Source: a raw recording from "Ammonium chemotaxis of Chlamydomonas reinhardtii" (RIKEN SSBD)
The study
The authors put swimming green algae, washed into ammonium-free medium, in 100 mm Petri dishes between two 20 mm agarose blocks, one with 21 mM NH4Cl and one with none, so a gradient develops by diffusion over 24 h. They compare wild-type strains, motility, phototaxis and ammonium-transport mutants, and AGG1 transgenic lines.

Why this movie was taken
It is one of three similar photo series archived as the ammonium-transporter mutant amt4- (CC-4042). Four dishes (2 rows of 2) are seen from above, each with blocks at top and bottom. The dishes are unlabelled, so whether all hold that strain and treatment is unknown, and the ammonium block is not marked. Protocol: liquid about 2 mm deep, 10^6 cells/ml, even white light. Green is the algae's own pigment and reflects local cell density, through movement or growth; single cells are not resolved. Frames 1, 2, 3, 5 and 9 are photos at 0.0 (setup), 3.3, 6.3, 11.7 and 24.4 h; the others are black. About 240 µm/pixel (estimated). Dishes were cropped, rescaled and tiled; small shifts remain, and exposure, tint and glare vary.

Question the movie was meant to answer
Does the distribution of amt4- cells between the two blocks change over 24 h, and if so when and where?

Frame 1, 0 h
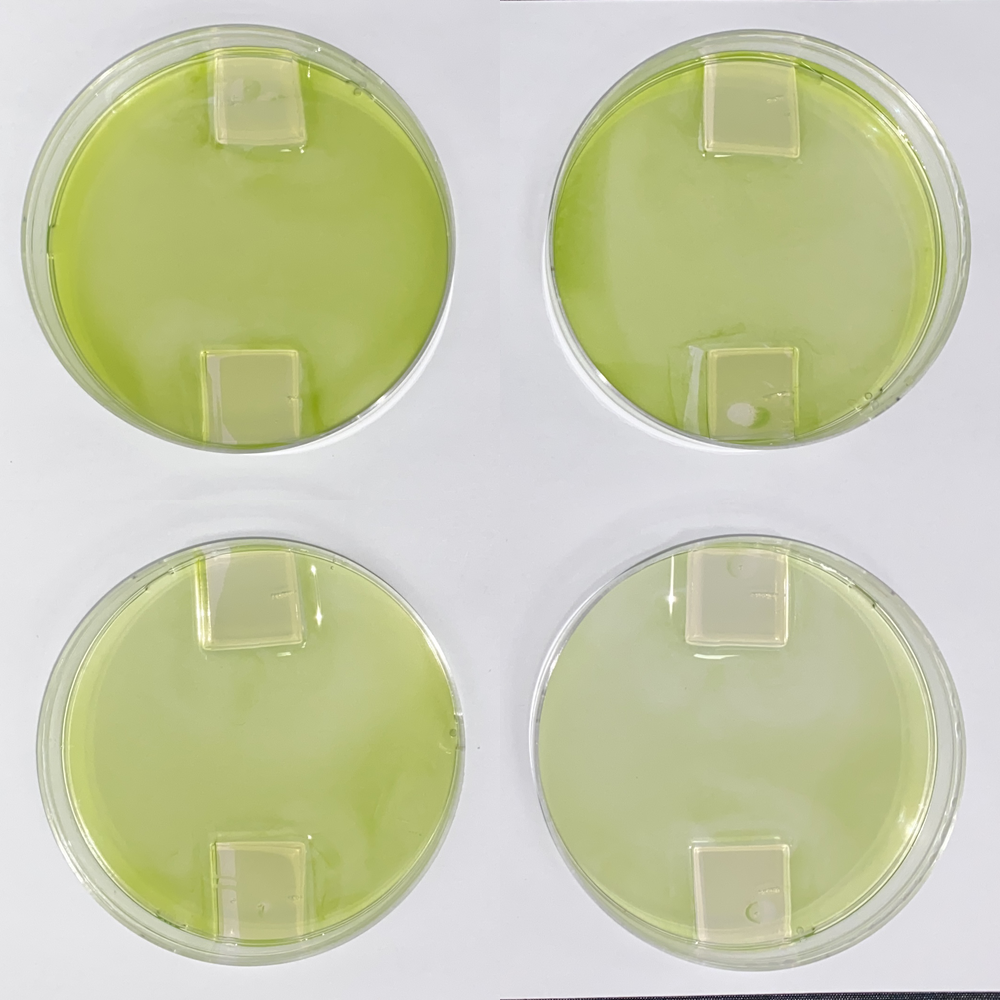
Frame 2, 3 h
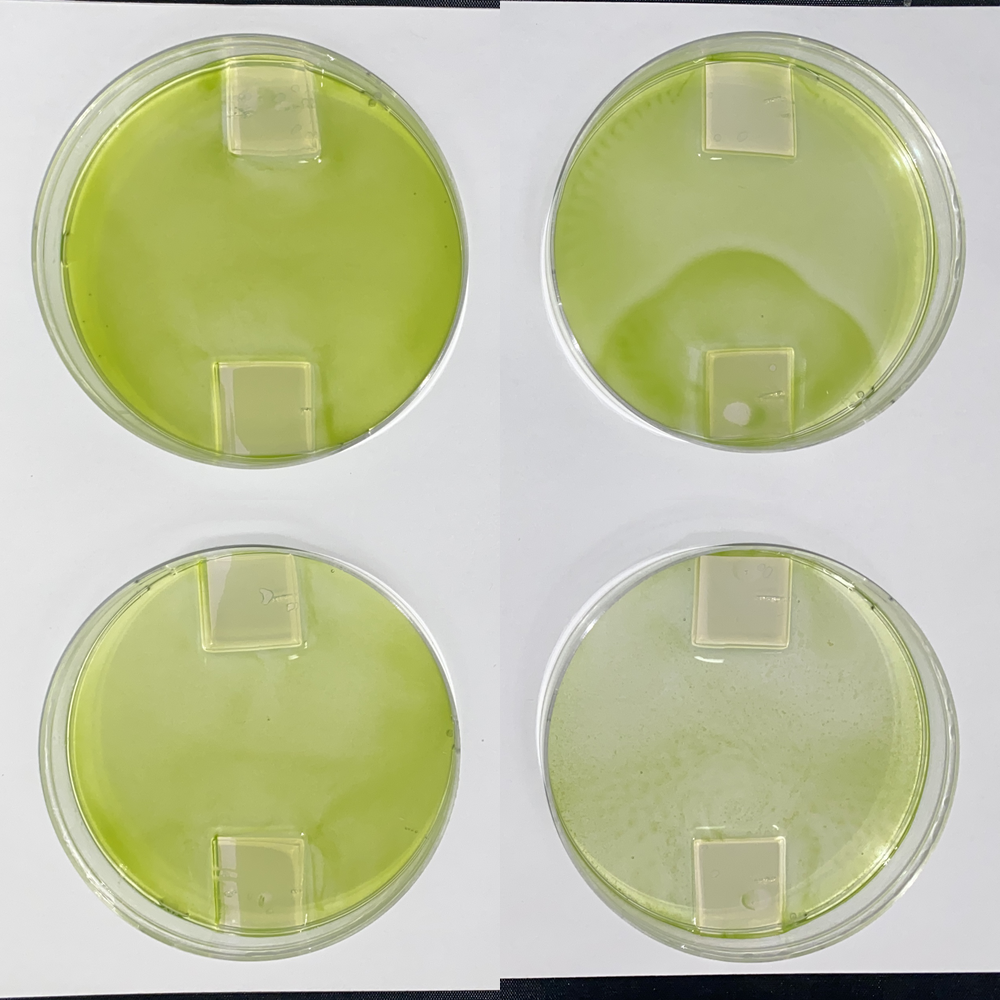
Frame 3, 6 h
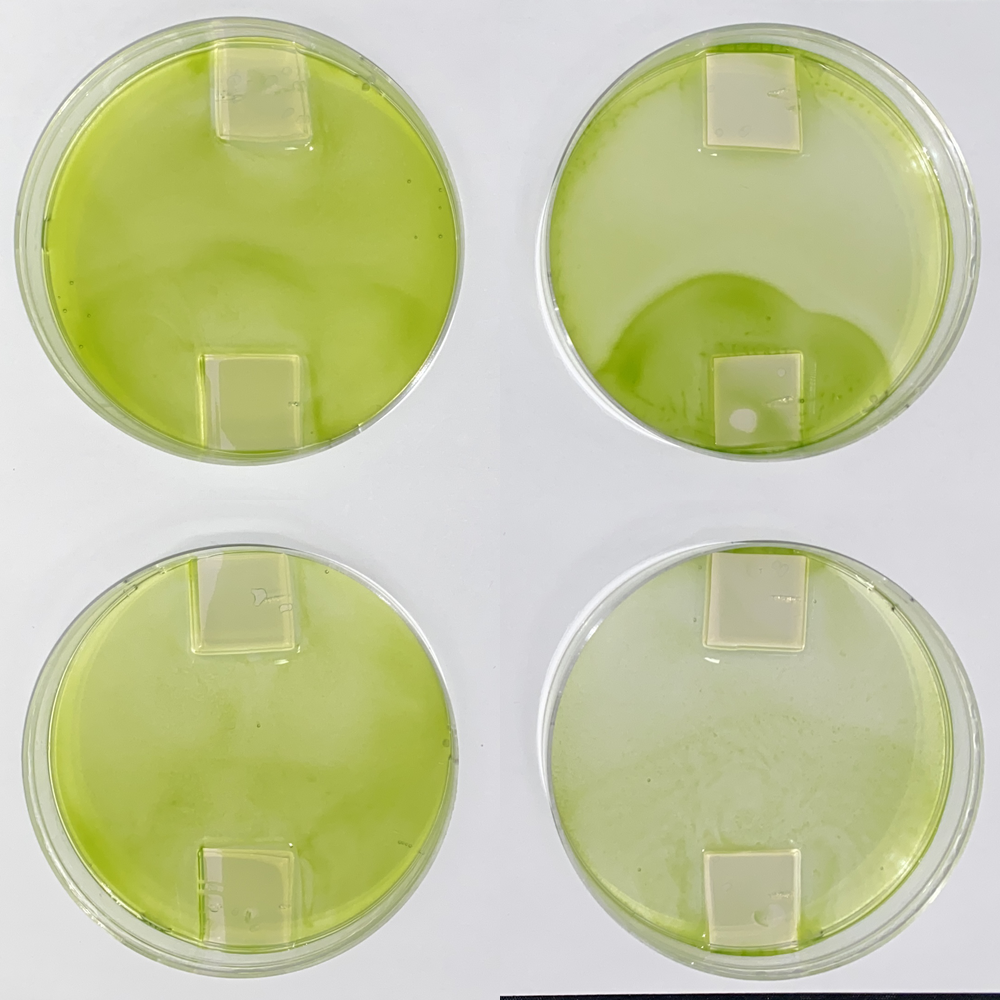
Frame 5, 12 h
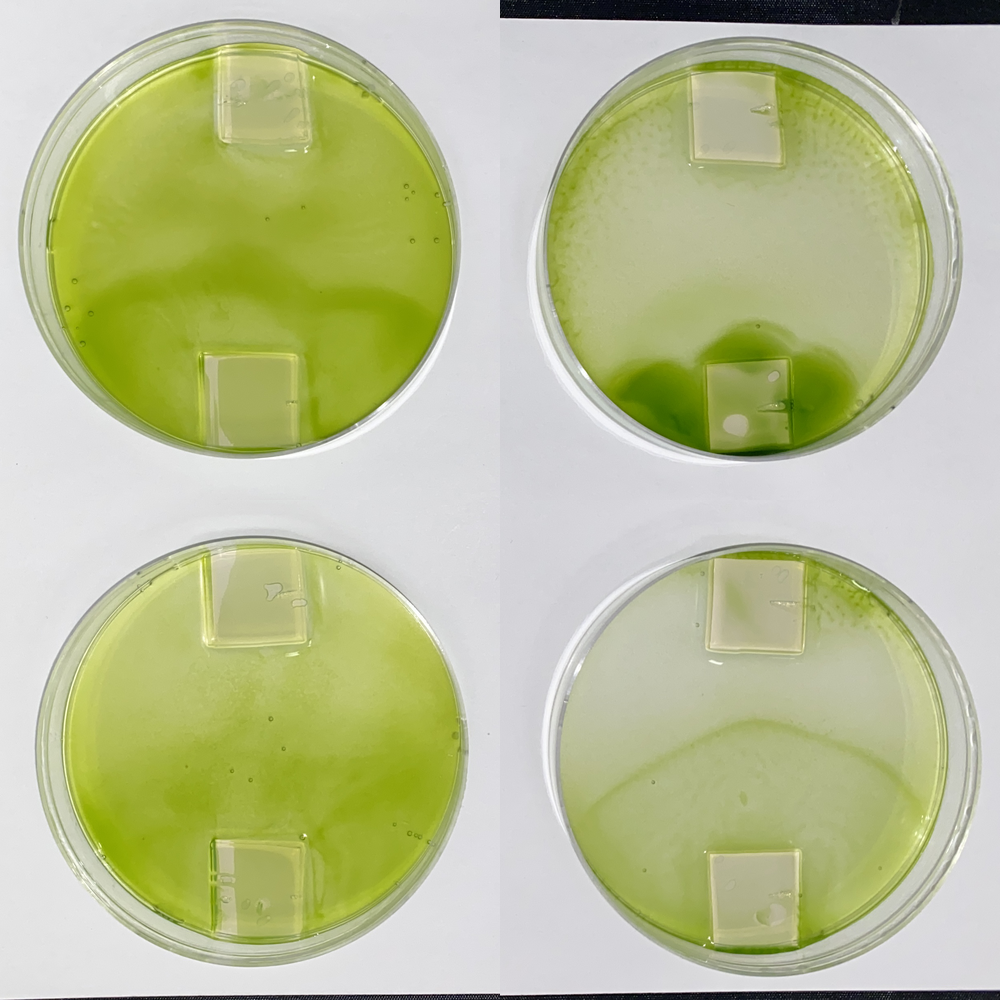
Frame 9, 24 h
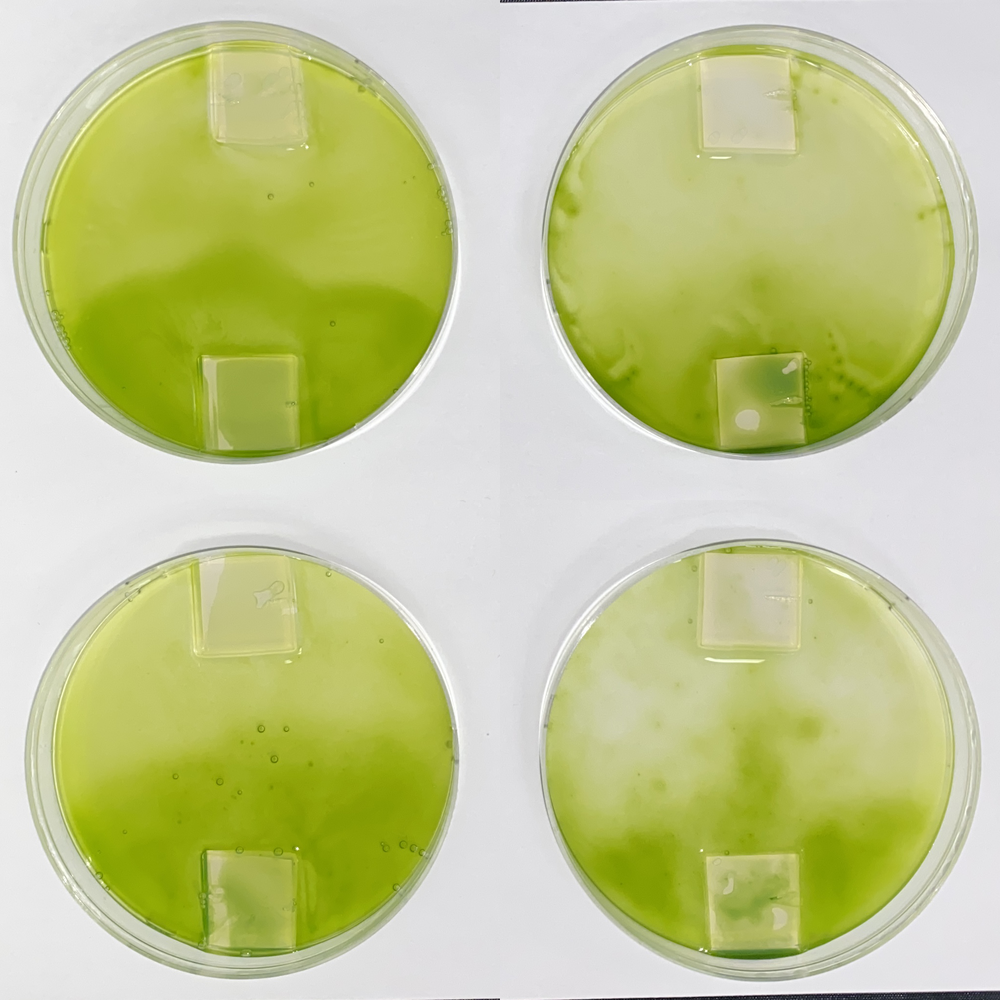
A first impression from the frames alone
Front retreats toward the presumed ammonium source while ammonium should be spreading outward. Seen: the sharp edge of the cell-rich dome lies about 24 mm from the block face at 3.3 h, 19 mm at 6.3 h and 9 mm at 11.7 h, while density inside rises and the outer suspension thins. Known: a fixed response threshold in a purely diffusing gradient should move outward at first. Inference: the crowd may take up ammonium fast enough to pull in its own gradient, or cells may follow the steepest part of the gradient or become less sensitive at the edge. If this is an ammonium-transport mutant, collective uptake would be notable.

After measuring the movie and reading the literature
Dense algal crowd contracts toward its ammonium block
In 2 of 12 dishes, filmed on different days, a sharp-edged crowd of swimming algae that forms about 24 mm from the presumed ammonium block draws in close to it between 3 and 12 hours, but ammonium was not measured, so the cause is unknown.

What decides the question was not recorded: ammonium was never measured, the dishes carry no strain label, and uptake was not blocked. The cause is therefore untested.

What is seen is solid in 2 of 12 dishes, the upper-right ones of two movies made on different days. Algae gather into a sharp-edged dome around the lower block, and the dome contracts. Here the crest lies 23-24 mm from the block at 3.3 h, 17-18.5 mm at 6.3 h and about 8 mm at 11.7 h. The other dish gives 24.5, 18.5 and about 4-12 mm. In both, the left flank stays put for the first interval. Three dishes of the third movie contract later and less clearly, one of them mainly by eye. Seven show no clear retreat. Distances are from the block face, and brightness is corrected against white paper, so exposure, cropping and dish shift do not explain it.

The visible lower half does not gain greenness during the retreat (3863, 3807, 3159). The crowd condenses; fresh recruitment is not shown.

The first reader saw a paradox because ammonium should spread outward. A model agrees for molecular diffusion with a fixed threshold: no contour retreats from 24 mm. But the block holds only about 17 µmol, and the paper's dye crossed half the dish in 3 h. Faster mixing makes high-concentration contours shrink by dilution, with a poor fit (4.2 mm). Uptake improves the fit (1.7 mm) at a very high rate and with free parameters. That shows possibility only.

The simplest reading, about 45%, is that the crowd keeps moving toward the source and the edge is its rear. It moves at about 0.5 µm/s, near the paper's 0.6-1.2 µm/s. The sharpening edge, fixed flank, residual shoulder and non-retreating dishes count against plain drift. Uptake gets about 25%. It is weakened because equally green left dishes do not retreat although their greenness rises, whereas it falls in the two clear dishes; strain and optical flattening confound that comparison. Dilution with flow gets about 20%.

The nearest known result is the source paper, PMC10319813, which I opened: the densest area forms near mid-dish at 3 h and reaches the source by 24 h. What remains is the edge behaviour and its difference between dishes. The authors set uptake aside because amt4- cells accumulate, which does not test whether a crowd reshapes the gradient. I found no report of that in algae, in a limited search. Sampling ammonium along a line, at several densities and with uptake blocked, would decide.

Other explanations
1. Collective uptake pulls in the gradient, about 25% as a substantial contributor. For: a finite-source model fits 24/18.5/8.6 mm better with uptake (rmse 1.7 mm; 0.4 mM/h, threshold about 0.03 mM, 4x molecular transport) than without (4.2 mm). Against: that rate would spend the 16.8 µmol in the block in about 4 h if saturated across 10 ml; at 1x transport no tested uptake fits (best 6.7 mm); the model has free parameters and static uniform cells. Equally green left dishes do not retreat (setup mid OD 0.094 v 0.077; 0.082 v 0.075), and there total greenness rises from about 6 to 12 h (main upper-left 6602 to 9257; 1_27_21 lower-left 6053 to 7793), while in the two clear dishes it falls. If greenness tracks growth, the dishes growing most retreat least, opposite to the simple uptake prediction; strain and OD flattening confound this. The paper reports amt4- chemotaxis as normal, but that tests accumulation, not gradient shaping.

2. Finite source plus mixing or flow, about 20%. Contours above the final mean concentration expand then shrink with no uptake. The lobed outline, fixed flank and dye reaching about half the dish by 3 h suit uneven flow. Against: best fit is poor, 18/17.9/12.7 mm at 15x transport.

3. Desensitisation, light or other causes, about 10%, untestable here.

4. Exposure, cropping or dish shift: rejected (paper-normalised OD, distances from block face).

5. Settling or growth alone: cannot move a sharp edge inward.

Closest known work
Nearest: PMC10319813 (opened; source). Same assay and the same inward movement of the dense area. Left as new: edge position over time in 2 of 12 dishes, its static flank, and dishes whose front stays put; none has a tested cause.
PMC11621555 (opened at matching passages): ammonium chemotaxis in lanes; repeats that AMT4 loss leaves chemotaxis normal. No retreating front in the passages read.
PMC4794234 (opened at matching passages): Dictyostelium breaking down attractant makes steep local gradients. Same general idea as rival 1; differs in organism and in moving away from depleted ground rather than toward a local source.
PMC8903832 (not opened, abstract): bacteria migrating in self-generated nutrient gradients.
PMC7066204 (not opened, abstract): self-generated gradients as robust cues.

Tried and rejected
- Automatic single-column edge over 12 dishes: fails near block shading or at low contrast; values under about 20 px discarded.
- Otsu area: threshold shifts with contrast (0.175, 0.163, 0.260), so 1097, 1093, 246 mm2 is not a fixed-density area. The 1_20_21 areas (1186 to 907, 1390 to 1074) share this weakness.
- Half-height distance: relative to the peak, so it shrinks when an inner core fills even if an outer edge stays; used only as support. Many values of 29.3 or 35.3 mm are near the search limit or rim shading. It reads 24.5 mm for the main UR left flank at 6.3 h, where steepest slope reads 26.9 mm.
- 1x diffusion, fixed threshold, no uptake: no contour retreats from 24 mm; best rmse 9.7 mm.
- Initial density as sole cause: equally green left dishes do not retreat.
- Recruitment into the dome: not supported by summed OD.
- Projection or excerpting: these are single photos from above; the rescaling and tiling change scale by a few percent at most by block size (inference), against a 60% change in distance. Depth is projected, so layering is unseen, and between-photo paths are unknown.
- Searches for ammonium self-depletion in algal chemotaxis: nothing found.

